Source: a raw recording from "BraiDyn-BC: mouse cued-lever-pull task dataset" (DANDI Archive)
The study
25 mice expressing GCaMP6s in excitatory neurons were imaged across the dorsal cortex over 15 sessions, while water-restricted and head-fixed, as they learned to pull a lever with the right forelimb within 1 s of a tone for water. The collection relates cortex-wide activity to movement and learning.

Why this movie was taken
One unselected excerpt of training day 5 (67 of 123 trials rewarded), female VGluT1-Cre::Ai162 mouse VG1-GC#130, awake. Imaged through intact skull; population calcium, not single cells. Olfactory bulbs top, visual cortex bottom, left hemisphere left. Left panel: blue-excited fluorescence, fixed contrast. Right: blue minus violet dF/F (brighter = more active), baseline each pixel's 25th percentile, -5.5% to +48%; some blood-flow signal remains on vessels. Clip 0-59.4 s, 199 frames, 0.3 s apart, each averaging 9 raw frames, so faster changes are blurred. Scale not recorded. Tones (0.2 s) with successful pulls: 3.9, 44.7 s; missed: 22.2, 52.3 s. Water: 4.0, 45.1 s. Longest pulls: 4.0-7.3, 45.1-49.1 s; many shorter ones between tones, e.g. 11.0-12.3, 30.4-32.2 s. Licks include 4.0-8.2, 11.0-12.0, 30.4-32.1, 45.1-48.9 s. Load-sensor movement peaks at 48-50 s.

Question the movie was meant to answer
Does activity across the dorsal cortex change around tones, pulls, licking and water, and if so where, when, and does it differ between rewarded, missed and uncued events?

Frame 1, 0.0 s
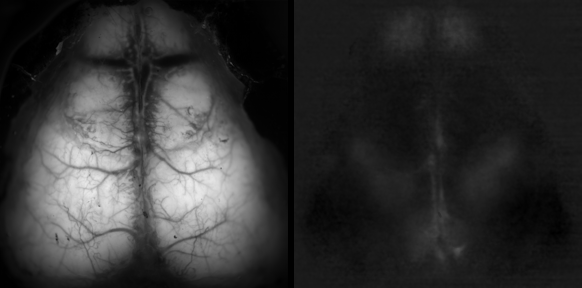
The excitatory neurons of this awake mouse's dorsal cortex carry GCaMP6s, which brightens when spiking lets calcium in, so each patch reports the pooled activity of many cells and their processes. Behind the olfactory bulbs lie frontal motor areas, then somatosensory cortex, with retrosplenial cortex along the midline and visual cortex at the back. In other work, forelimb and licking movements engage motor and somatosensory cortex, often along with widespread activity linked to arousal. Because the right forelimb pulls, left sensorimotor cortex is the natural place to look for a one-sided response. The recording will test whether tone, pull, licking and water recruit these areas differently when a trial is rewarded, missed or uncued.

About 4 s before the first tone, frontal and posterolateral areas sit near or below their own low baseline. Activity is slightly raised, by 1-4%, in both olfactory bulbs, perhaps with sniffing, and in matching oblique bands across posterior somatosensory and parietal cortex. A brief lever pull and a lick contact are recorded at this moment, so the bands may already reflect a small movement rather than rest; their symmetry does not suggest a purely right-limb command. The sharper streaks along the midline and the small posterior spot follow large vessels, so they probably include residual blood-flow signal. The strong raw fluorescence mostly reflects indicator expression and illumination, not current firing.

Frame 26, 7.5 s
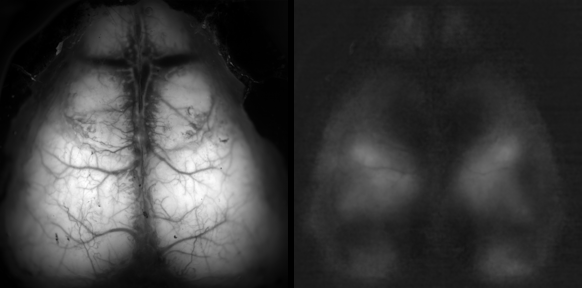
The rewarded trial recruits sensorimotor cortex on both sides within about 0.3 s of the tone and pull, then shifts as pulling and licking continue. At 1.2 s most of the cortex had fallen quiet. From 1.8 s medial frontal and retrosplenial cortex rose to about 8 and 13% at 3.0 s, then declined before the tone, while the olfactory bulbs stayed at or near the bottom of their range from 2.1 to 4.5 s, perhaps reflecting a change in breathing or arousal.

Lateral frontal, forelimb and lateral somatosensory cortex jump at 4.2 s and peak at 4.5 s, about 11-14%, then decline although pulling and licking go on. A second, separate surge lifts the oblique bands, probably limb and trunk somatosensory with adjoining parietal cortex, at 6.0-6.3 s to about 20%; visual cortex rises by 7.5 s. Medial frontal cortex stays comparatively dim.

The first peak follows tone, pull, lick and water so closely that this trial cannot separate them. The later surge fits sustained movement and sensory feedback. The response is largely bilateral, so licking, posture and arousal probably contribute, but by 7.5 s forelimb somatosensory cortex is stronger on the left (15 versus 11%), as right-limb feedback would predict.

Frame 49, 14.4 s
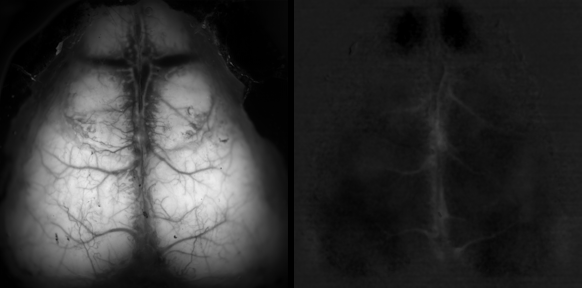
An uncued bout now recruits much the same network as the rewarded trial, only more weakly. A second short pull at 7.7-8.4 s first re-excites lateral somatosensory and visual cortex, with forelimb cortex again stronger on the left. Once pulling and licking end, most of that activity is lost between 8.7 and 9.9 s, slower than it switched on. Medial frontal and retrosplenial cortex then rise to about 5 and 8% at 10.2 s, and are declining at 10.8 s when visual cortex and bulbs are below baseline. A similar medial rise preceded the rewarded pull; it could be preparation, but could equally mark a quiet state.

During the uncued pull and licking from 11.0 s, lateral frontal cortex reaches about 7% on both sides and forelimb somatosensory cortex is clearly stronger on the left (14 versus 8% at 12.0 s), which fits right-forelimb command or feedback. With no tone or water, this favours movement, licking or arousal as the main drivers; the longer rewarded bout may explain its larger response. The bulbs peak at 12.9 s, perhaps with sniffing, and a left visual patch outlasts the bands. By 14.4 s the cortex is quiet, and the sharp vessel pattern is probably residual blood flow.

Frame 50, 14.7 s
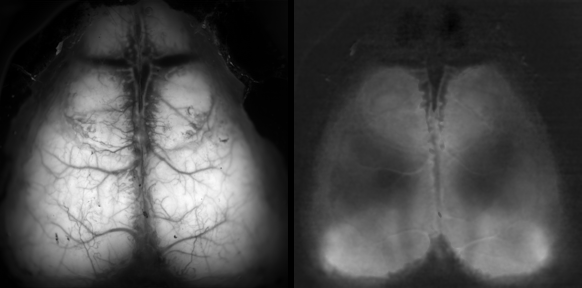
A broad, synchronous burst of excitatory activity sweeps both hemispheres within a single 0.3 s step, in a different pattern from the pull bouts. Visual cortex responds most, by about 24%, especially toward its posterolateral edge on each side, and medial frontal and retrosplenial cortex join in at 17-20%. The oblique somatosensory-parietal bands that led during the pulls now lag, rising only 4-6%, and the olfactory bulbs stay low.

Such a fast onset fits many neurons firing together better than blood flow, which changes over a second or more. A lighting change is also unlikely, because the response follows cortical areas while the bulbs hardly change, and the blue-excited fluorescence itself rises by a similar amount. Signal over the posterior midline vessels rises too, but this may be light scattered from the active cortex beside them.

No tone, water, pull or lick contact is recorded here, and the load sensor is near its lowest, so a movement of the head or body is an unlikely source. The burst may therefore be a spontaneous event of quiet wakefulness, or a response to an unrecorded sight, sound or arousal shift. It shows that widespread bilateral activity need not mark a rewarded trial.

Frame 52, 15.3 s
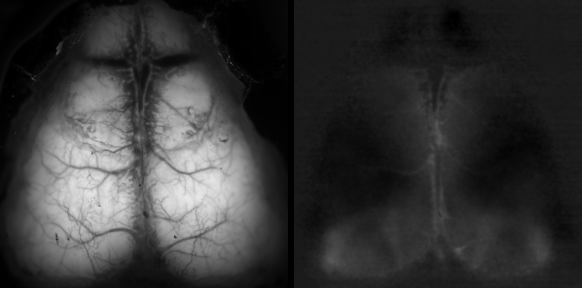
The burst ends almost as abruptly as it began, and the areas do not let go together. By 15.0 s frontal, retrosplenial and lateral cortex have lost about a third or more of their rise on both sides, while visual cortex keeps over 80%. By 15.3 s visual cortex has fallen from about 21 to 5%, leaving a faint posterolateral remnant, and the somatosensory-parietal bands sit below their baseline.

This suggests a single brief volley of excitatory firing rather than the sustained drive of the pull bouts, perhaps with inhibition cutting it short; the prolonged visual signal may mean longer firing there. The last step is steep for GCaMP6s, whose half-decay in visual cortex of another GCaMP6s line averaged 0.36 s with wide spread [PMC4177405], but it lies within that spread. Added blood absorption could sharpen the fall. The image is displaced by only a small fraction of a pixel and the blue-excited fluorescence falls as well, so brain movement or an imperfect blue-violet subtraction is an unlikely main cause; the different timing between areas argues against a lighting change. The surviving midline streaks follow vessels and are probably residual blood flow.

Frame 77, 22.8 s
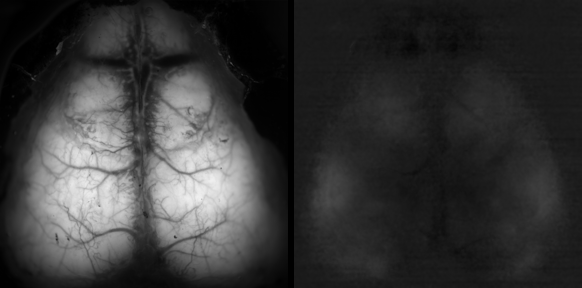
The missed tone has so far drawn only a weak cortical response. In the 0.3 s that includes the tone (22.2 s), lateral patches rise from about 3 to 8% on the left and 3 to 6% on the right, remaining raised at 22.8 s, while most other cortex changes little and the olfactory bulbs peak and then fall. The patches could be auditory or neighbouring somatosensory cortex answering the tone, but the rise had already begun at 21.6-21.9 s and the first, rewarded tone showed no such rise before the pull. Lateral frontal and forelimb cortex, which responded within 0.3 s of the rewarded tone and pull, stay within about 3% of baseline after this one.

Before the tone, the brief burst was followed by movement. Licking and a pull start at 15.9 s, 1.2 s after the burst, and lateral frontal and somatosensory cortex reach 11-17% on both sides by 16.5 s; during a further pull at 17.1-17.7 s activity shifts to the oblique bands and the bulbs. This is the usual bout response without tone or water. Most cortex is quiet at 19.2 and 20.4 s, apart from a faint right posterolateral patch. The bulbs and lateral frontal cortex rise again at 21.6 s, before the tone and with no recorded pull or lick, so some frontal signal may reflect other behaviour.

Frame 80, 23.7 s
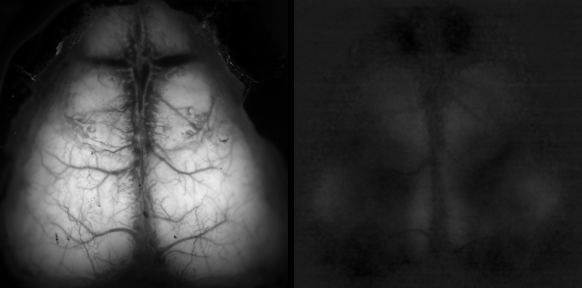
The missed tone does not recruit the sensorimotor network. At 23.4 s, 1.2 s after the tone, somatosensory cortex sits 3-4% below baseline on both sides, and lateral frontal cortex has not exceeded about 3% since the tone, whereas in the rewarded trial both had peaked at about 11-14% within 0.6 s. Without a pull, licking or water, the larger response is absent, which fits movement, licking or reward as its drivers better than the sound itself.

The lateral patches fade through 23.4 s, so any tone response was brief and small, although weak patches return at 23.7 s. Activity then shifts to the midline: retrosplenial cortex starts to rise at 23.4 s and is clear at 23.7 s, about 4%, joined by medial frontal cortex, while visual cortex and the bulbs are low.

This resembles the medial phase that preceded the pulls at 4.0 and 11.0 s, but now it follows a missed tone and no pull or lick is recorded at this point. It may be the start of preparation for an uncued movement, or a quiet or disengaged state.

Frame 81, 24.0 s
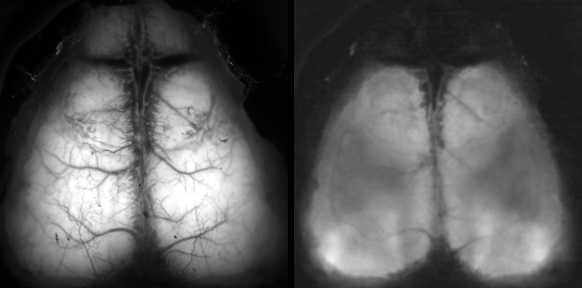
A second cortex-wide burst erupts within 0.3 s, closely repeating the 14.7 s event. Excitatory populations brighten together on both sides, most strongly at the posterolateral edges of visual cortex, by about 35%. Frontal and retrosplenial cortex join at 20-28%, the oblique somatosensory-parietal bands rise less, at 14-18%, and the olfactory bulbs stay low.

The burst comes 1.8 s after the missed tone. That delay, and the tone-free first burst, argue against a simple sound response. No pull or licking is recorded here and the load sensor is again low, although a startle, visual stimulus or small facial movement remains possible.

The blue-excited fluorescence itself brightens across the cortex by a similar amount, so this is not a violet-subtraction error, and the image hardly shifts. The repeated pattern favours recurrent synchronous firing, perhaps spontaneous. In some other GCaMP6 lines, brief, large, bilaterally symmetric events proved to be interictal-like, though they were usually smaller or rarer in visual and retrosplenial cortex [PMC5604087]; that is a possibility here, but needs electrical recording. The medial rise at 23.4-23.7 s may have been a lead-in rather than disengagement.

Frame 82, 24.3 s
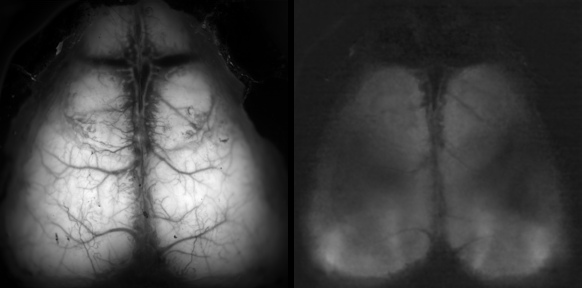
The second burst is already collapsing, and every area falls together. Frontal, retrosplenial and lateral cortex lose well over half of their rise within 0.3 s on both sides, with forelimb and lateral somatosensory cortex closest to baseline. Visual cortex loses about half, from 31 to 14%, and its posterolateral edges stay brightest, about 18%, with a fainter medial strip in each hemisphere. These zones may be higher visual areas flanking primary visual cortex, but no area map confirms that.

The visual lag is smaller than in the first burst, where visual cortex had kept most of its signal at this stage. Two bursts with the same spread still suggest that a shared circuit fires one brief volley and then shuts off, probably through inhibition or recovery after strong firing. Visual edges may fire longer, or simply build up more calcium to clear.

The blue-excited fluorescence dims too, so the fall is not a subtraction effect. A halving in about 0.3 s is compatible with GCaMP6s clearance, which halved in 0.36 s on average in visual cortex of another GCaMP6s line [PMC4177405], so firing probably stopped almost at once.

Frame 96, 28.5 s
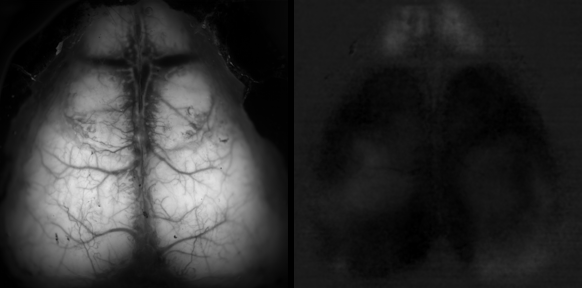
The sensorimotor network now activates as the mouse starts to lick and pull, 1.4 s after the burst. At 24.9 s the burst is gone and lateral cortex lies below baseline, while the oblique somatosensory-parietal bands are slightly raised, more on the right. Licking starts at 25.4 s, and at 25.5 s the bands and forelimb cortex jump to 14-19%, then exceed 20% on both sides through 27.0 s, larger than in the first rewarded trial. Lateral frontal cortex peaks near 12% at 26.1 s as the bulbs join. Two very short pulls follow at 26.3 and 26.8 s. At 27.0 s frontal cortex fades while the bands persist, and most cortex is quiet by 27.9 s.

The first burst was likewise followed, 1.2 s later, by licking and pulling with this network, so the burst may lead to movement or arousal whose command and feedback drive the bands; two cases could still be chance. Blue-excited fluorescence rises over the bands, favouring calcium over added blood, which would darken it. The midline vessel signal flares in the same 0.3 s as licking starts, too early for a delayed blood-flow response to it; a rapid change in vessel filling or slight brain movement is more likely. Strong sensorimotor activity needs no water, whereas an isolated very short pull at 28.1 s, without licking, draws no visible response.

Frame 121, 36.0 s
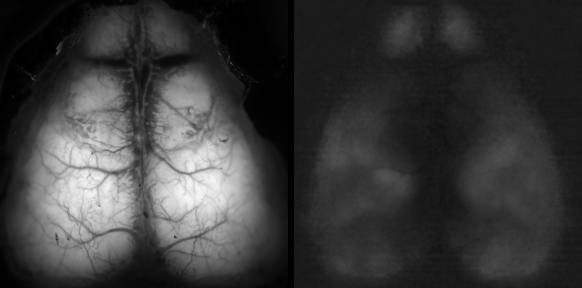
The cortex runs through its medial-to-lateral sequence twice, each time around an uncued pull. At 29.4 s, 1 s before the first pull, medial frontal and retrosplenial cortex step up to about 12% with the posterolateral visual edges, while the bulbs are low; by 30.0-30.3 s this medial signal has collapsed. As pulling and licking start at 30.4 s, lateral frontal and somatosensory cortex take over on both sides, reaching 10-15% by 31.2 s, with medial frontal cortex dim. The oblique bands and bulbs are prominent at 32.4 s, then quiet by 33.6 s.

A weaker cycle follows. Medial areas rise at 34.8 s, just before a short pull and licking at 35.0-35.5 s; lateral cortex and the bands peak at 35.4-35.7 s, then bulbs and visual cortex at 36.0 s. The medial phase thus repeatedly precedes pulls, which favours preparation, arousal or a breathing change. In other mice, self-initiated lever pulls are preceded by cortex-wide activity changes lasting seconds [PMC9671502].

Midline vessel signal rises with the medial phase and flares again as each bout begins (30.6, 35.1 s), so it may colour the retrosplenial signal; it is too prompt to be a delayed residue of movement. Neither cycle needed tone or water.

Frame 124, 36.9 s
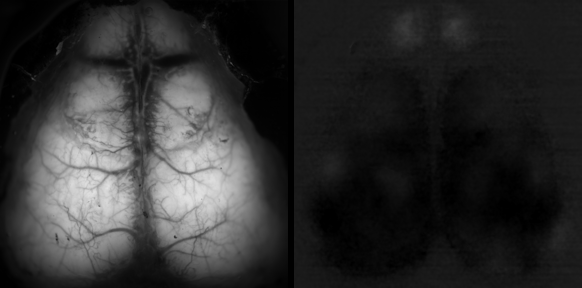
The weak, uncued cycle now ends, and excitatory activity drains from both hemispheres within 0.9 s, after the short pull and licking stopped at 35.5 s. Lateral frontal cortex and the retrosplenial midline lose their signal first. Visual cortex, more on the right, is still raised at 36.3 s, and the medial end of the left oblique band holds on to 36.6 s. By 36.9 s only the bulbs and a small left lateral patch, probably somatosensory, stand clearly above their surroundings. This staggered fall is slower than the bursts' collapse, and fits a drive withdrawn area by area plus GCaMP6s decay.

Posterolateral cortex ends darkest, below its own baseline on both sides. Blue-excited fluorescence dims too, so this probably reflects reduced firing, although blood absorption may contribute. The bulbs outlast most of cortex, perhaps following sniffing, which need not track the cortical cycle.

The midline vessel signal does not emerge here: it had flared as the bout began and keeps falling to below baseline, so its faint line stands out only because the cortex around it is darker.

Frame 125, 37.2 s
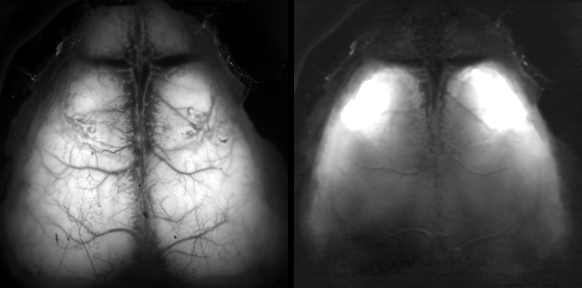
Excitatory neurons in lateral frontal cortex of both hemispheres discharge together in the largest event so far. From near baseline, their corrected signal reaches the +48% display limit within 0.3 s, and the uncorrected blue-excited fluorescence rises about 60% over the same patches. These probably cover secondary and primary motor cortex, including areas that control the jaw and tongue in other work. A weaker rise, about 30%, extends back over the forelimb and lateral somatosensory cortex, though scattered light may broaden it. Posterior visual cortex and the bulbs barely join.

This differs from the two earlier bursts, which favoured posterolateral visual cortex, so one shared circuit does not explain all bursts. No medial rise precedes it either, so that phase is not a necessary lead-in.

A short uncued pull is recorded at 37.3-37.7 s, starting within this same 0.3 s sample, so discharge and movement coincide and their order cannot be resolved. No tone, water or licking is recorded and the load sensor is low. Every earlier pull raised lateral frontal cortex by only 11% or less, so an ordinary movement command does not explain the size. The discharge may have triggered the pull. An interictal-like event is plausible: in affected GCaMP6 lines these were nearly always bilateral and largest in antero-lateral cortex [PMC5604087]. Only electrical recording could decide.

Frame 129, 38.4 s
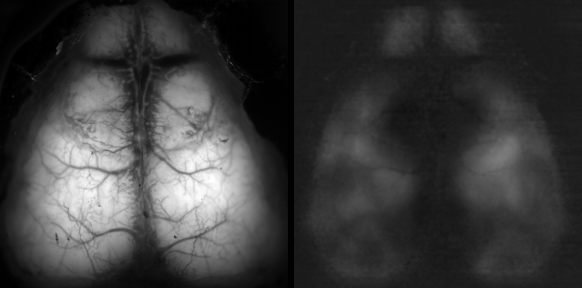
The frontal discharge dies away over about 1.2 s and leaves the somatosensory-parietal bands, active since the discharge began, as the main signal on both sides. Lateral frontal cortex still reaches the display limit at 37.5 s, then falls to about 14% at 38.1 s and 5% at 38.4 s. In the uncorrected blue-excited fluorescence it halves in roughly 0.5 s, within the range reported for GCaMP6s (0.36-0.51 s on average in two transgenic lines [PMC4177405]), which supports a neural origin.

Forelimb cortex and the bands were already raised by 27-33% and 12-13% at 37.2 s, in part perhaps by scattered light. The medial bands hold at 13-18% through 38.1 s as frontal cortex empties, showing activity of their own; visual patches and then the olfactory bulbs rise last. The uncued pull at 37.3-37.7 s without licking probably supplies movement feedback, with arousal and sniffing adding to it. The bands are stronger on the right, so right-forelimb feedback alone does not account for them; frontal output could also drive them directly.

Medial frontal cortex has returned to baseline. The midline vessel signal flares briefly at 37.2-37.5 s, as at the start of other bouts, more likely from brain movement or blood than neurons.

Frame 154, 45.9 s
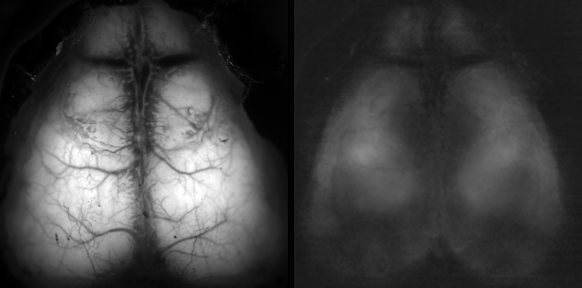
The second rewarded trial recruits bilateral sensorimotor cortex with the pull rather than the tone. As the tone sounds at 44.7 s, and at 45.0 s, lateral frontal and forelimb cortex stay near baseline. They rise at 45.3 s, just after pull, water and licking begin at 45.1 s, and by 45.9 s reach about 10 and 15-20%, while medial frontal cortex stays dim. The first rewarded response also came within 0.3 s of its pull, and the missed tone drew none. A compact focus, probably forelimb somatosensory cortex, is stronger on the left (20 versus 15%), as in the uncued bout at 12.0 s, which fits right-limb feedback added to a shared licking or arousal signal.

Earlier, lateral frontal cortex fell below baseline at 39.0-39.6 s where it had discharged, suggesting suppression or uncorrected blood absorption. Then a fourth abrupt burst, at 39.9 s, lit visual cortex (about 26% left, 19% right), with retrosplenial and medial frontal cortex, and collapsed by 40.5 s; lateral frontal and forelimb cortex did not join. Licking and a short uncued pull followed from 40.7 s, 0.8 s after it: midline vessels flared, lateral frontal cortex rose to 7%, and the bands reached 11-18% by 42.0 s, stronger on the right, fading by 43.5 s. As after both earlier posterior bursts, movement came next.

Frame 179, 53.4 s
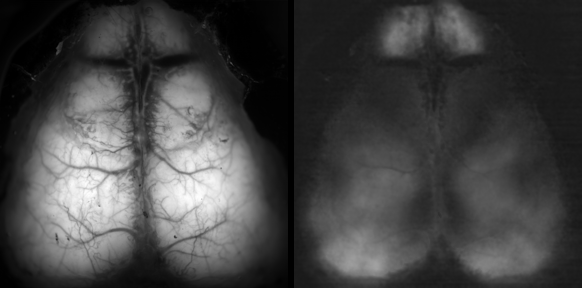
The strongest sustained activity of this trial comes after the lever pull and licking, not with the water. While the mouse still pulls and licks, at 47.1-48.3 s, lateral frontal activity weakens and the somatosensory-parietal bands remain on both sides. The left forelimb focus, 20 versus 14% at 46.2 s, has nearly evened out by 47.4 s, so it accompanies the early pull.

From 48.3 s somatosensory, lateral and posterior visual cortex and the bulbs brighten broadly, and after pulling and licking stop at 49.1 s they stay high, with lateral frontal cortex dim. This coincides with the load-sensor peak, so whole-body movement and arousal are likely drivers. A brief lick bout at 51.3-51.5 s adds a further step: medial and lateral frontal cortex rise to 8-12%, the bands reach about 25%, and the midline vessel signal flares with the first lick. Activity remains high through 52.2 s, too long for GCaMP6s decay alone.

The second missed tone therefore meets an already active cortex, and forelimb cortex falls from 23 to 5% over the next 0.9 s instead of rising. By 53.4 s posterior visual cortex climbs again, and somatosensory cortex has just begun to turn up. No frontal-sensorimotor recruitment follows the tone within 1 s, as after the first miss.

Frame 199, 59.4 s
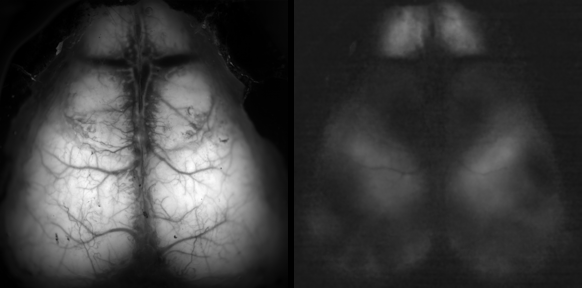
The excitatory network goes through another active-quiet cycle and nearly completes a second as the clip ends, each around uncued licking and pulling. Licks start at 53.6 s and a pull at 54.1 s, 1.8 s after the missed tone and too late for reward. Somatosensory cortex climbs from 53.7 s, and by 54.3 s lateral frontal cortex (about 10%) and the bands (15-20%) are bright on both sides. The second miss was thus followed by recruitment, but with the late movement, not the sound.

Most cortex is quiet by 56.4 s, with lateral patches below baseline; a very short pull at 55.6 s without licking does not slow the fall. Medial frontal and retrosplenial cortex rise faintly at 57.3 s, then sharply at 58.2 s as licking and a pull start at 58.3 s. Midline vessels flare in the same sample, so blood flow or brain movement may inflate that medial step. Forelimb cortex peaks at 58.8 s, the bulbs at 59.1 s, and by 59.4 s the bands and bulbs dominate while medial frontal cortex is dim, repeating the medial-to-lateral order.

In this excerpt, rewarded, missed and uncued periods share a largely bilateral network, engaged whenever the mouse licks and pulls. Two trials of each cued outcome cannot isolate tone or reward.

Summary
Excitatory neurons of the dorsal cortex act here as a coupled, largely bilateral network whose pooled calcium rises with licking and pulling. At the start of each of 11 recorded lick-pull bouts, lateral frontal and somatosensory cortex brighten within about 0.5 s (for example 4.2, 16.2, 25.5, 30.6, 45.3, 53.7 s); the oblique somatosensory-parietal bands and olfactory bulbs follow or outlast them, probably reflecting sensory feedback, arousal and sniffing. Isolated very short pulls without licking (28.1, 55.6 s) draw no visible response. Medial frontal and retrosplenial cortex often rise first, about 1 s or less before a bout. The broadest sustained activity, 48.6-52.2 s, accompanies the load-sensor peak and largely outlasts the pull.

Four abrupt bursts interrupt this pattern. Those at 14.7, 24.0 and 39.9 s favour visual cortex and collapse within about 0.6 s; that at 37.2 s saturates the display in lateral frontal cortex, about 60% in uncorrected fluorescence, and fades over about 1.2 s. Midline vessels flare as most bouts begin, from rapid vessel filling changes or slight brain movement.

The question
The movie answers partly. Activity changes around licking and pulling, not around the tone alone. In the second rewarded trial the cortex stays near baseline after the tone (44.7-45.0 s) and rises only once pull, water and licking begin at 45.1 s; in the first, all four come within 0.2 s and the response appears at 4.2 s, peaking at 4.5 s. Uncued bouts engage the same areas without tone or water, sometimes as strongly (25.5-27.0 s). After the missed tones, frontal and forelimb cortex did not rise within 1 s; the second miss was followed by recruitment only with late licking and pulling (53.6-54.3 s). Forelimb cortex is stronger on the left in some bouts (7.5-8.4, 12.0, 45.9-46.5 s) but not in others, so right-limb control adds modestly to a bilateral signal. Movement, licking or arousal therefore explains more than sound or reward, but pulls, licks and water overlap, and two trials per cued outcome cannot isolate tone or reward.

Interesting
First, the synchronous bursts (14.7, 24.0, 37.2, 39.9 s) could be interictal-like discharges, reported in some other GCaMP6 lines as large, brief, bilaterally symmetric events, mostly antero-lateral [PMC5604087], or strong physiological volleys. I am fairly confident they are mainly neural: blue-excited fluorescence shows them, the image barely shifts, the load sensor is low, and similar abrupt events recur in other sessions of this mouse and in another, resting mouse. Which kind is unsure; electrical recording and control mice without GCaMP would test this.

Second, each posterior burst is followed by licking and pulling after 0.8-1.4 s (15.9, 25.4, 40.7 s), and the frontal burst coincides with a pull (37.3 s). Bursts may trigger movement or share its arousal. With frequent bouts and so few bursts, confidence is low to moderate; face and pupil video over many bursts, then brief optogenetic activation of each origin, could separate these.

Third, medial activity precedes several bouts (peaks at 3.0, 10.2, 29.4, 44.4 s), suggesting preparation or an arousal shift; cortex-wide changes seconds before self-initiated pulls are known in other mice [PMC9671502]. Confidence is moderate; pupil and breathing measurements across many bouts, with better blood correction, would test it.

